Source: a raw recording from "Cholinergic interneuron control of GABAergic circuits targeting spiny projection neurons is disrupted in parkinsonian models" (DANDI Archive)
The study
The authors ask how striatal cholinergic interneurons, which release acetylcholine, act on GABAergic circuits targeting spiny projection neurons, comparing control mice with Parkinson's disease models.

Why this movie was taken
It is one of many repeated trials, in control and model mice, made to measure electrically evoked acetylcholine release. It is mouse 2 of the Parkinson's model group (male C57BL/6; keywords list dopamine depletion, method not given), slice 1, field 4, trial 1. A live 280 µm sagittal slice of striatum is imaged by two-photon (920 nm) with GRAB-ACh3.0, a membrane sensor that brightens on binding extracellular acetylcholine. Left: fluorescence, fixed contrast. Right: dF/F against the 3 s before the pulse, from -20% (black) to +150% (white), the same scale in every clip. The scanned disc is 50 µm across (0.13 µm pixels); black corners and central dot are unscanned. There are 212 frames over 10.84 s, about 51 ms apart. One electrical pulse is logged at 4.95 s, from a bipolar electrode outside the field. Frames are smoothed in space and over three frames in time, so onsets are slightly blurred; fine flicker is photon noise. Motion and bleaching are uncorrected. No structures are labelled.

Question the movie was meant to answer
Does the acetylcholine signal change around a single electrical pulse in this slice, and if so when, where, by how much and for how long?

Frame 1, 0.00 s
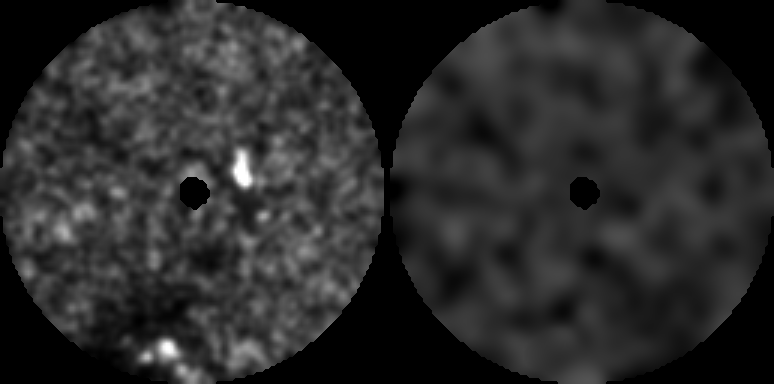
Striatal neuropil here is at rest, with no acetylcholine release that stands out anywhere in the field. GRAB-ACh3.0 dF/F is not quite zero: it averages about 9% above the pre-pulse reference across the whole disc, with weak mottling on top that looks like photon noise. A raised start this even could be sensor not yet bleached, a focus still settling, or slightly more ambient acetylcholine; the next seconds will help to tell.

Cholinergic interneurons are a small percentage of striatal neurons, but their axons branch densely and, in other slice work, fire spontaneously at roughly 3-10 Hz (PMC8878708). Their varicosities release acetylcholine onto muscarinic and nicotinic receptors, including nicotinic receptors on GABAergic interneurons that inhibit spiny projection neurons. Acetylcholinesterase then clears it quickly. GRAB-ACh3.0, in cell membranes, reports the balance of release and clearance, with its own binding and unbinding kinetics slowing the readout.

The fine, grainy fluorescence across the disc fits sensor-bearing membranes of tightly packed dendrites, axons and perhaps glia, too thin to resolve. A dim area near the lower edge is probably a cell body, vessel or fibre bundle lacking sensor membrane. The few intense spots, one about 5 µm long, do not stand out in dF/F, so they may be sensor-rich membrane, trapped protein or autofluorescence rather than release sites.

The pulse at 4.95 s will test how much acetylcholine these axons can release together in the Parkinson's model, and how quickly it is removed.

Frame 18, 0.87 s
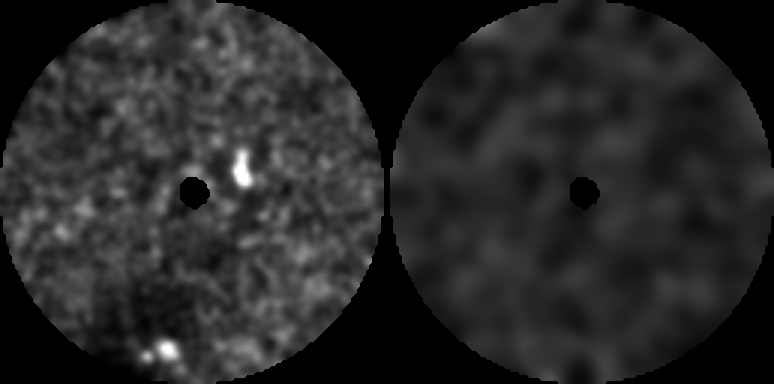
The striatal neuropil stays at rest, with no acetylcholine rise that spreads, persists or recurs in one place over these 0.87 s. Small dF/F patches come and go between sampled frames, including a faint one beside the unscanned centre at 0.72 s that is gone by 0.87 s, so they cannot be told from photon noise.

This quiet does not mean the cholinergic axons are silent. If their interneurons fire spontaneously here, as in other slices, unsynchronised release from scattered varicosities, quickly broken down by acetylcholinesterase, could give a steady low level or transients too small to detect. What is missing is a large, synchronised release across the field.

The sensor signal is, however, sinking slowly over the whole disc, from about 9% to 5-6% above the pre-pulse reference. Photobleaching or a settling focus would do this everywhere at once and is the likeliest cause; a small fall in ambient acetylcholine would look similar. The intense spots and dim area hold their places, consistent with fixed structures.

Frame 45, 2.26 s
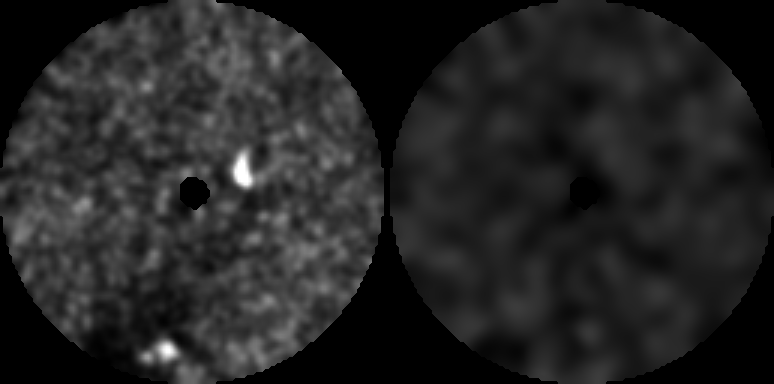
The striatal neuropil remains at rest through 2.26 s, with no acetylcholine event distinguishable from noise. Bright and dark dF/F patches, such as the dark one beside the unscanned centre now, shift or vanish between sampled frames rather than spreading outward and decaying from a fixed site.

In other slices, cholinergic interneurons fire several times per second, roughly 3-10 Hz (PMC8878708), so axons here may well have carried several spikes over these 1.4 s. If so, their release was probably too sparse and unsynchronised to lift the signal across the field, with acetylcholinesterase limiting build-up and the sensor's slow unbinding blending small releases into a steady level. Low firing in this slice would look the same.

The field-wide signal keeps sliding, from 5-6% to about 2% above the reference, and passes into the 3 s baseline window at about 1.95 s without a step. The fall is smooth and shared by the whole disc, as bleaching or slow focus drift would be, so the later response will be measured against a quiet but gently sinking reference.

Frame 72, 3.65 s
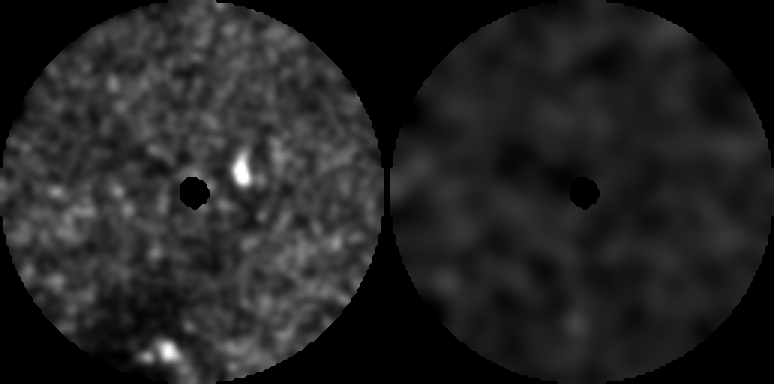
The striatal neuropil shows no release event between 2.26 and 3.65 s, with the pulse still 1.3 s away. Small dF/F patches brighten and darken to a similar degree and do not stay put: a faint bright one at 2.72 s and a dark one at 3.19 s are each gone by the next sampled frame.

The dark patches are no better evidence of biology than the bright ones. A shared pause in cholinergic interneuron firing could lower ambient acetylcholine and dim the sensor, but because each axon field spans far more than 50 µm, that would probably dim much of the disc together and then recover, which is not seen.

The field-wide signal slips only a further 1-2 points, far less than in the first second. The slide is therefore slowing, as bleaching commonly does once the most labile sensor has gone. It is now small enough to leave a nearly level reference for the pulse, but it means the sensor's resting brightness is not a fixed measure of ambient acetylcholine.

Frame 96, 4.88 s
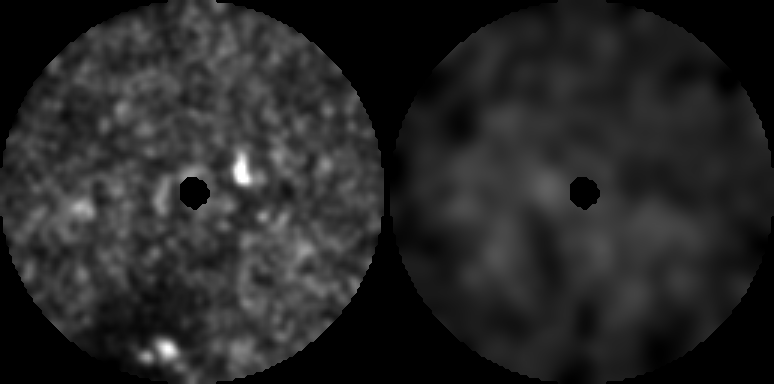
The striatal neuropil stays at rest through 4.83 s, then shows what is very probably the foot of evoked acetylcholine release. At 4.88 s, GRAB-ACh3.0 dF/F is higher across much of the middle of the field, averaging about 12-16% near the centre with patches near 30%, while parts of the rim stay near or below zero. Earlier noise patches were small and balanced by dark ones; this rise is broader and mostly one-sided.

It appears about 70 ms before the logged pulse, but it need not mean that axons released early. The three-frame smoothing mixes in the next frame, whose scan spans 4.95 s, and so carries the start of the response backward. If the disc is scanned as a spiral ending near the middle, only the centre of that next frame would have been read after the pulse, so the central bias need not mark release sites.

Control and Parkinson's model recordings from the same study show the same foot, centre-weighted, in the same frame. A spontaneous synchronous release or a chance fluctuation would not repeat like that, so both are now unlikely.

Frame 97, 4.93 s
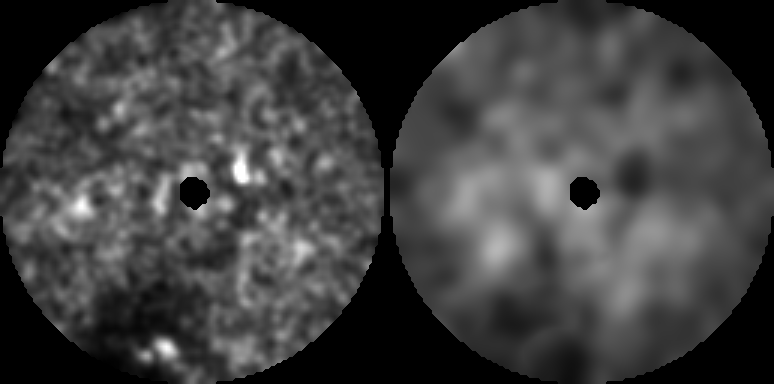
The cholinergic axons are now releasing acetylcholine together across the field. GRAB-ACh3.0 dF/F climbs within one frame from about 10% to roughly 30-50% over most of the disc, with patches near 90-100%, far beyond the earlier flicker. This strengthens the reading of 4.88 s as the blurred foot of the evoked response. The pulse probably fires many axons at once, directly or through excitatory and other inputs to cholinergic interneurons, so release outruns acetylcholinesterase.

The neuropil brightens almost everywhere rather than from one spreading focus, as expected of dense varicosities. The strongest patches, left of and below the centre, may reflect local release or sensor density, but noise and scan timing also contribute.

The intense spot beside the centre barely rises while the neuropil around it does, and the one near the lower edge also lags. That favours autofluorescence or trapped, unresponsive protein over sensor-rich membrane.

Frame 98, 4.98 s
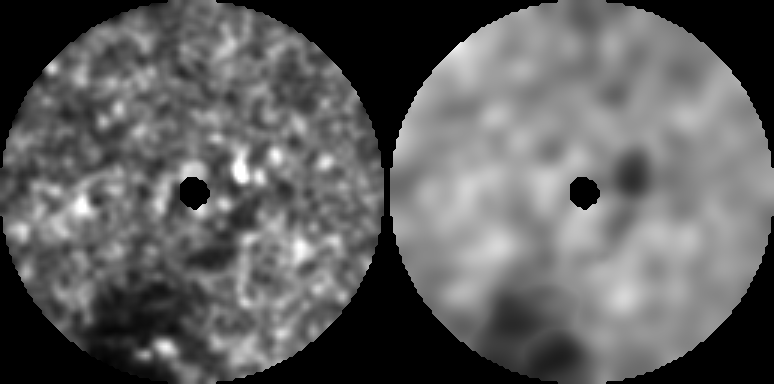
The acetylcholine signal is still climbing and now involves nearly the whole neuropil: GRAB-ACh3.0 dF/F rises from roughly 30-50% to about 70-90% over most of the field, with patches near 110-120%. One pulse probably triggers most release within milliseconds, so much of this further rise may reflect sensor binding, local diffusion and the three-frame smoothing rather than continued axon firing.

The rim, which lagged at 4.93 s, has largely caught up, so the earlier central bias was probably scan timing, not a central release focus. Patches left of and below the centre remain among the strongest, but neighbouring smoothed frames share data, so they are not yet proven hot spots.

The intense spots beside the centre and near the lower edge still barely respond, strengthening the case for fluorescence that does not sense acetylcholine. The dim area also lags, at roughly 20-30%, as expected of a cell body, vessel or fibre bundle with little sensor membrane.

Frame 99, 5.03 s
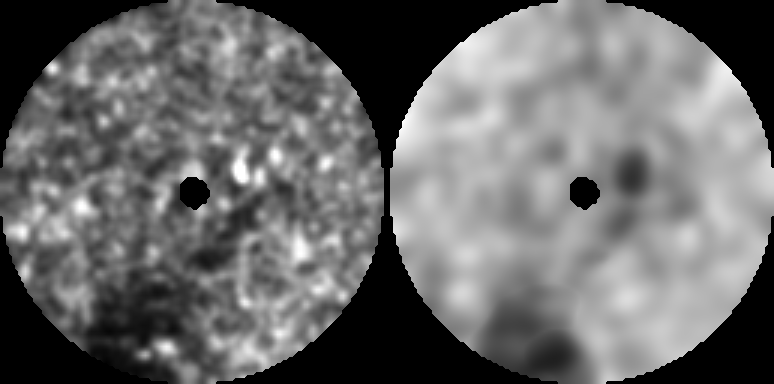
The evoked acetylcholine signal is still rising but slowing, so sensor occupancy is probably nearing its peak about 80 ms after the pulse. GRAB-ACh3.0 dF/F over most of the neuropil goes from about 70-90% to 85-105%, a smaller step than the last. With most release probably finished, acetylcholinesterase and diffusion may already be lowering free acetylcholine while the sensor catches up.

Most of the gain is toward the rim, parts of which reach 120-130%, while the middle has levelled off and patches left of the centre have faded slightly. A later scan of the centre in each frame would explain both its early lead and its earlier plateau. Those left-hand patches now look less like fixed hot spots; one below and right of the centre persists, though smoothing shares data between frames.

A narrow dim strip below and right of the centre rises less, to roughly 30-50%, probably a process or small vessel with little sensor membrane. The intense spots remain nearly unresponsive.

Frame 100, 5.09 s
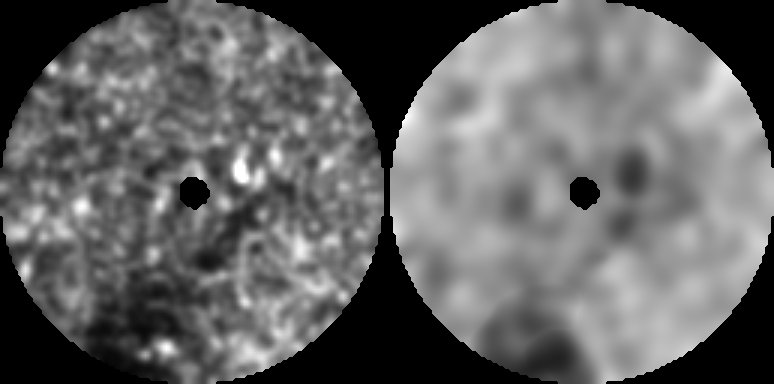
The acetylcholine signal has passed its peak and begun to fall about 140 ms after the pulse, so breakdown and diffusion now outweigh release and further sensor binding. GRAB-ACh3.0 dF/F over most of the neuropil eases from about 85-105% to roughly 75-95%, which puts the peak near 5.03 s. The drop is small but widespread, unlike the balanced flicker before the pulse. Acetylcholinesterase and diffusion have probably already lowered free transmitter, with the sensor's slower unbinding delaying the readout by an amount the movie cannot give.

Centre and rim now fall by similar amounts, about 8-10 points, while parts of the rim stay near 110-120%, in line with the scan-timing difference suggested earlier. A small patch left of the centre drops from about 60% to 40% while its surroundings lose far less; one frame cannot say whether this is noise. The neuropil below and right of the centre dims with the rest but stays about 10 points above the field average, so it remains a candidate for stronger or longer local signal. The intense spots and dim area remain poorly responsive.

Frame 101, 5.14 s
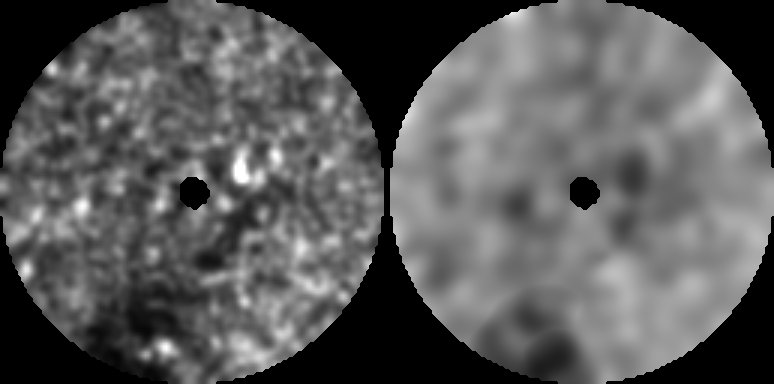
The acetylcholine signal keeps falling across the neuropil about 190 ms after the pulse, confirming that the decline at 5.09 s was the start of recovery. GRAB-ACh3.0 dF/F over most of the field drops from about 75-95% to roughly 55-80%, a larger step than the last, with no new focus of release. Acetylcholine clearance and unbinding from the sensor both shape this decline. In other striatal slices, inhibiting acetylcholinesterase lengthens the decay of the same sensor's signal (PMC13449880), so the pace is not the sensor's alone, although the real transmitter pulse was probably briefer than this signal.

The whole field dims, as expected when clearance acts throughout the tissue, while only small parts of the outer rim remain above 100%. The small patch left of the centre falls further, to about 20-25%, some 40 points below its surroundings and well beyond the resting flicker of a patch this size. Its resting fluorescence is above average, which argues against a sensor-poor structure; unusually brief local acetylcholine is possible, but one patch in one trial cannot show it.

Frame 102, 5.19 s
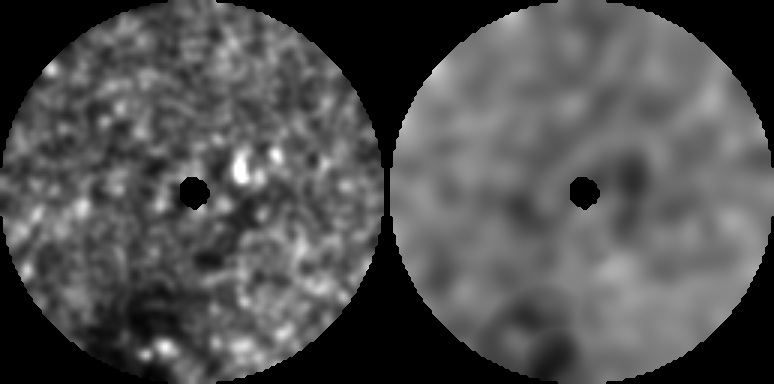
The neuropil continues to recover, with the acetylcholine signal falling everywhere and no second release visible about 240 ms after the pulse. GRAB-ACh3.0 dF/F over most of the field goes from about 55-80% to roughly 45-70%, so over a third of the peak is gone within about 160 ms. This drop resembles the last one. Such a smooth decline fits acetylcholinesterase and diffusion clearing the transmitter while occupied sensors unbind; lingering low-level release could slow it, but the three cannot be separated here.

The outer rim falls too, with only small parts of the upper left edge still near 100%. Recovery is shared but not perfectly even: neuropil below and right of the centre still averages about 68%, against 53-60% above and to the right.

The small patch left of the centre has nearly stopped falling, at about 20%, while its surroundings dim toward it, so the gap begins to close as it would if local acetylcholine had simply gone sooner there. The dim area near the lower edge shows a rounded outline about 13 µm across, which would suit a cell body, although blur around the unresponsive spots beside it may draw part of that edge.

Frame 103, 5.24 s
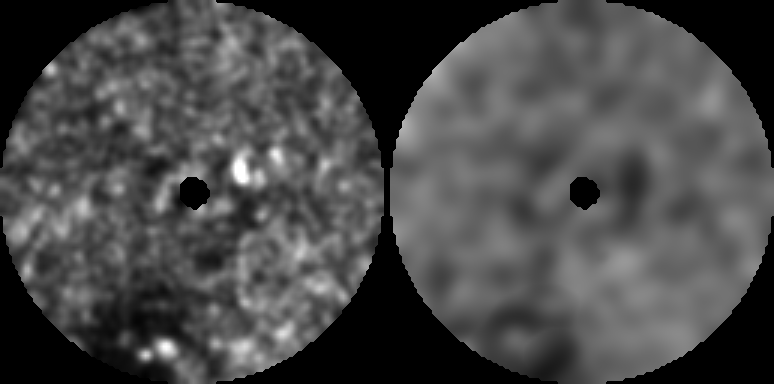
The acetylcholine signal keeps decaying across the neuropil about 290 ms after the pulse, with no sign of renewed release. GRAB-ACh3.0 dF/F over most of the field falls from roughly 45-70% to 35-58%, so the signal has lost nearly half its peak in some 200 ms. This step looks slightly smaller than the last two, as expected if acetylcholine is cleared and leaves the sensor at a rate proportional to what remains, though one frame cannot establish an exponential.

The neuropil below and right of the centre again stays above its surroundings, at about 60% against a field mean of 47%, while dimming with them. It has done so in frames far enough apart not to share smoothed data, so the difference is more than flicker. Stronger or longer local release, slower clearance, or an optical effect of that part of the field could each cause it. The intense spot beside the centre, at roughly 20%, trails far below the neuropil, as expected of fluorescence that does not sense acetylcholine and only picks up blur from its neighbours.

Near the lower edge, the rounded outline keeps its place and now encloses a slightly brighter middle. It is therefore not noise, but a brighter middle is not what a sensor-poor cell interior would show, so a cell body remains unproven.

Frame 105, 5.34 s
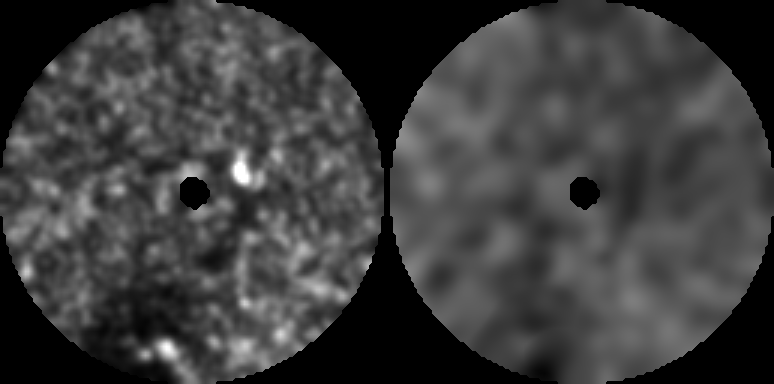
The acetylcholine signal keeps decaying across the neuropil about 390 ms after the pulse, with no second release. GRAB-ACh3.0 dF/F over most of the field falls from roughly 35-58% to 20-43%, so nearly two thirds of the peak is gone some 310 ms after it. Losing about half in a little over 200 ms and nearly two thirds by 310 ms fits a roughly exponential return, as expected of acetylcholine clearance followed by sensor unbinding, although weak lingering release could also slow the tail.

Recovery is now visibly uneven. Neuropil above and to the right averages about 26%, against about 42% at the upper left and below and right of the centre, and large areas like these differ by only a few points at rest. Acetylcholine may be cleared at different rates over tens of micrometres, or release may have ended sooner in some parts; uneven optics could also contribute. The patch below and right of the centre has lost its sharp edge but belongs to the slower area. The rounded outline near the lower edge is harder to see because the response around it has faded, leaving its identity open. The neuropil has not yet reached baseline.

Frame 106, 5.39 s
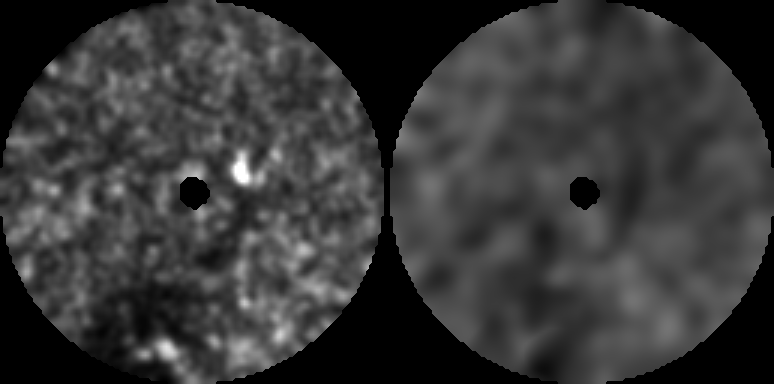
The acetylcholine signal is still draining from the neuropil about 440 ms after the pulse, but more slowly. GRAB-ACh3.0 dF/F over most of the field eases from about 20-43% to roughly 15-36%, a step of about 7 points against the 11-12 per frame seen soon after the peak. The shrinking steps strengthen the case for a roughly exponential return, as expected when the amount of acetylcholine cleared, and the number of sensors released, follows what is left, though weak residual release would also stretch such a tail.

A small patch below and left of the centre now sits near baseline, whereas the area below and right of it stays at about 35%, roughly twice the 18-21% above and to the right. A gap this wide over areas this large exceeds the pre-pulse flicker, so parts of the neuropil do seem to recover at different rates in this trial. Whether that reflects local acetylcholine or the way this part of the field is imaged cannot be told here. No new release focus appears, and most of the neuropil remains above its resting level.

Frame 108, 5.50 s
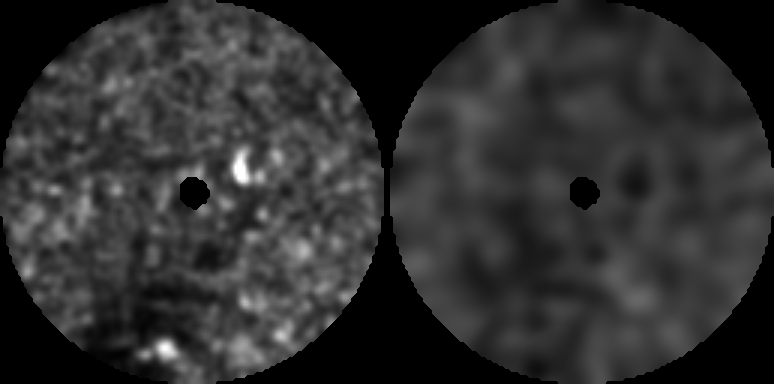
The acetylcholine signal continues to drain from the neuropil about 550 ms after the pulse, without a second release. GRAB-ACh3.0 dF/F over most of the field slips from roughly 15-36% to 7-24%, leaving perhaps a sixth to a fifth of the peak. A loss of about half in a little over 200 ms, nearly two thirds by 310 ms and about four fifths by 470 ms still fits a single roughly exponential return for the field as a whole, with a time constant of about 260-280 ms. That gives no hint yet of a separate slow tail, so prolonged acetylcholine release need not be invoked, though a weak one could hide in the noise.

The field average hides some unevenness. Neuropil above and to the right, at about 13%, is ahead, while the area below and right of the centre stays near 24%, with a patch approaching 50%; its local time constant is nearer 340 ms. In other recordings from this study the same part of the field is often slower than average too, so optics or scanning may contribute as well as local acetylcholine. The intense spot beside the centre now stands out as a near-zero patch against neuropil that is still slightly raised, in keeping with fluorescence that does not sense acetylcholine.

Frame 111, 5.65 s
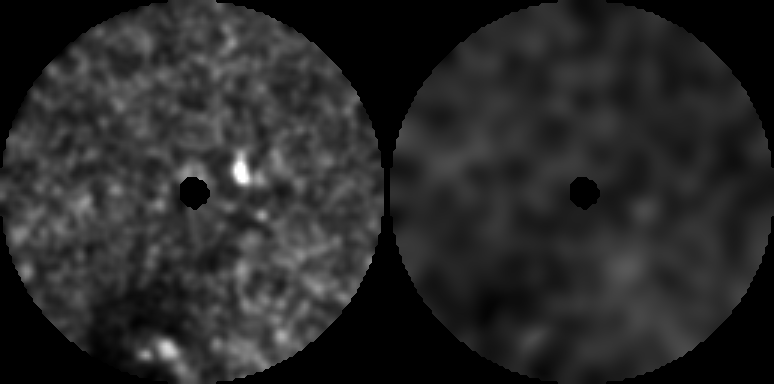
The neuropil is close to resting level about 700 ms after the pulse, with most of the evoked acetylcholine signal gone and no second release. GRAB-ACh3.0 dF/F over most of the field slips from roughly 7-24% to 0-15%, averaging about 7%. A single exponential with a time constant near 260-280 ms predicts 8-10% above rest now, and the resting level had itself been sinking by a few percent, so that description still holds without needing prolonged release. Acetylcholinesterase has probably removed nearly all the free transmitter, while the last occupied sensors unbind.

The intense spot beside the centre no longer stands out in dF/F, because the neuropil has fallen to its near-zero level. The dim area near the lower edge dips slightly below zero in places, but its low resting fluorescence makes that unreliable as a sign of reduced ambient acetylcholine. The area below and right of the centre averages about 17% against 3-4% above and to the right, so its slower recovery persists. Its brightest point lies about 4 µm from that at 5.50 s, which argues against one fixed release site but not against a slower region.

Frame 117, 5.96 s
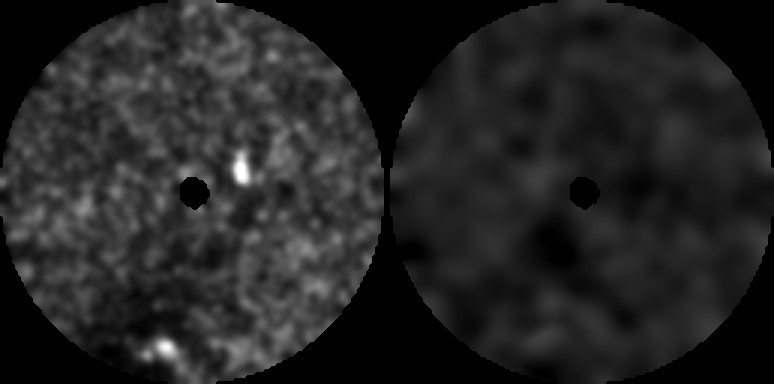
The neuropil has almost returned to rest about 1 s after the pulse. GRAB-ACh3.0 dF/F over most of the field eases from about 0-15% to within a few percent of zero, averaging about 1%. Because fluorescence was already sinking slowly before the pulse, the true resting line probably lies 2-3% below zero by now, so a few percent of the evoked signal may remain. A time constant near 280 ms predicts a remnant of about that size, so any extra slow tail of release must be weak.

The tissue shows no clear field-wide dip below baseline. In other work, cholinergic interneurons often pause after synchronous activation; a pause here could lower ambient acetylcholine, but only if resting release were large enough to detect. Dark patches do not show one: one above and left of the centre at 5.81-5.86 s is gone by 5.91 s, and another below the centre now is equally local. The area below and right of the centre was still about 7 points above the upper right at 5.75-5.86 s but has now joined its surroundings. It therefore recovered more slowly, without leaving a lasting focus.

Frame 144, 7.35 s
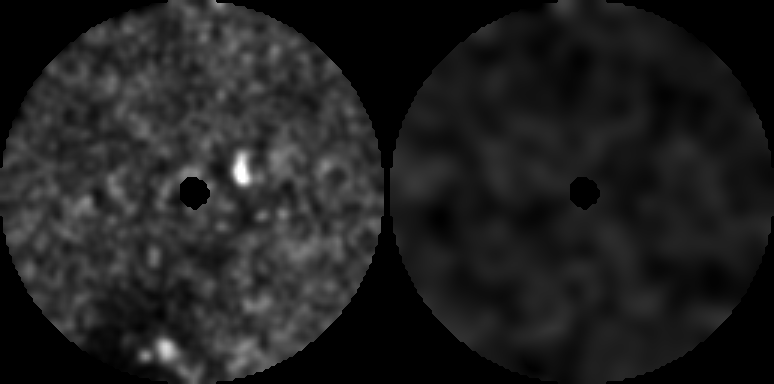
The striatal neuropil finishes its recovery between 5.96 and 7.35 s, and the acetylcholine signal has neither rebounded nor left a visible slow tail up to 2.4 s after the pulse. GRAB-ACh3.0 dF/F averages about 1% at 5.96 s, crosses zero near 6.2 s and levels off at about -3 to -5% from roughly 6.5 s. The first part of that fall is probably the last of the evoked signal, so the sensor took nearly 1.5 s to come fully to rest.

The neuropil now sits below its pre-pulse level. A pause in cholinergic interneuron firing, lowering ambient acetylcholine, could do this, but fluorescence was already sinking before any pulse, and the new level lies close to where that slide was heading. The intense spot near the lower edge, which barely responds to acetylcholine, has dimmed by a similar fraction. Slow bleaching or focus drift is therefore the simplest cause.

Most dark patches are brief, but neuropil just below the centre tends to stay several percent darker than the rest. Such a small fixed difference suits a slight change of focus better than acetylcholine. The intense spots and dim area keep their places, so gross tissue movement is unlikely to explain the return to baseline.

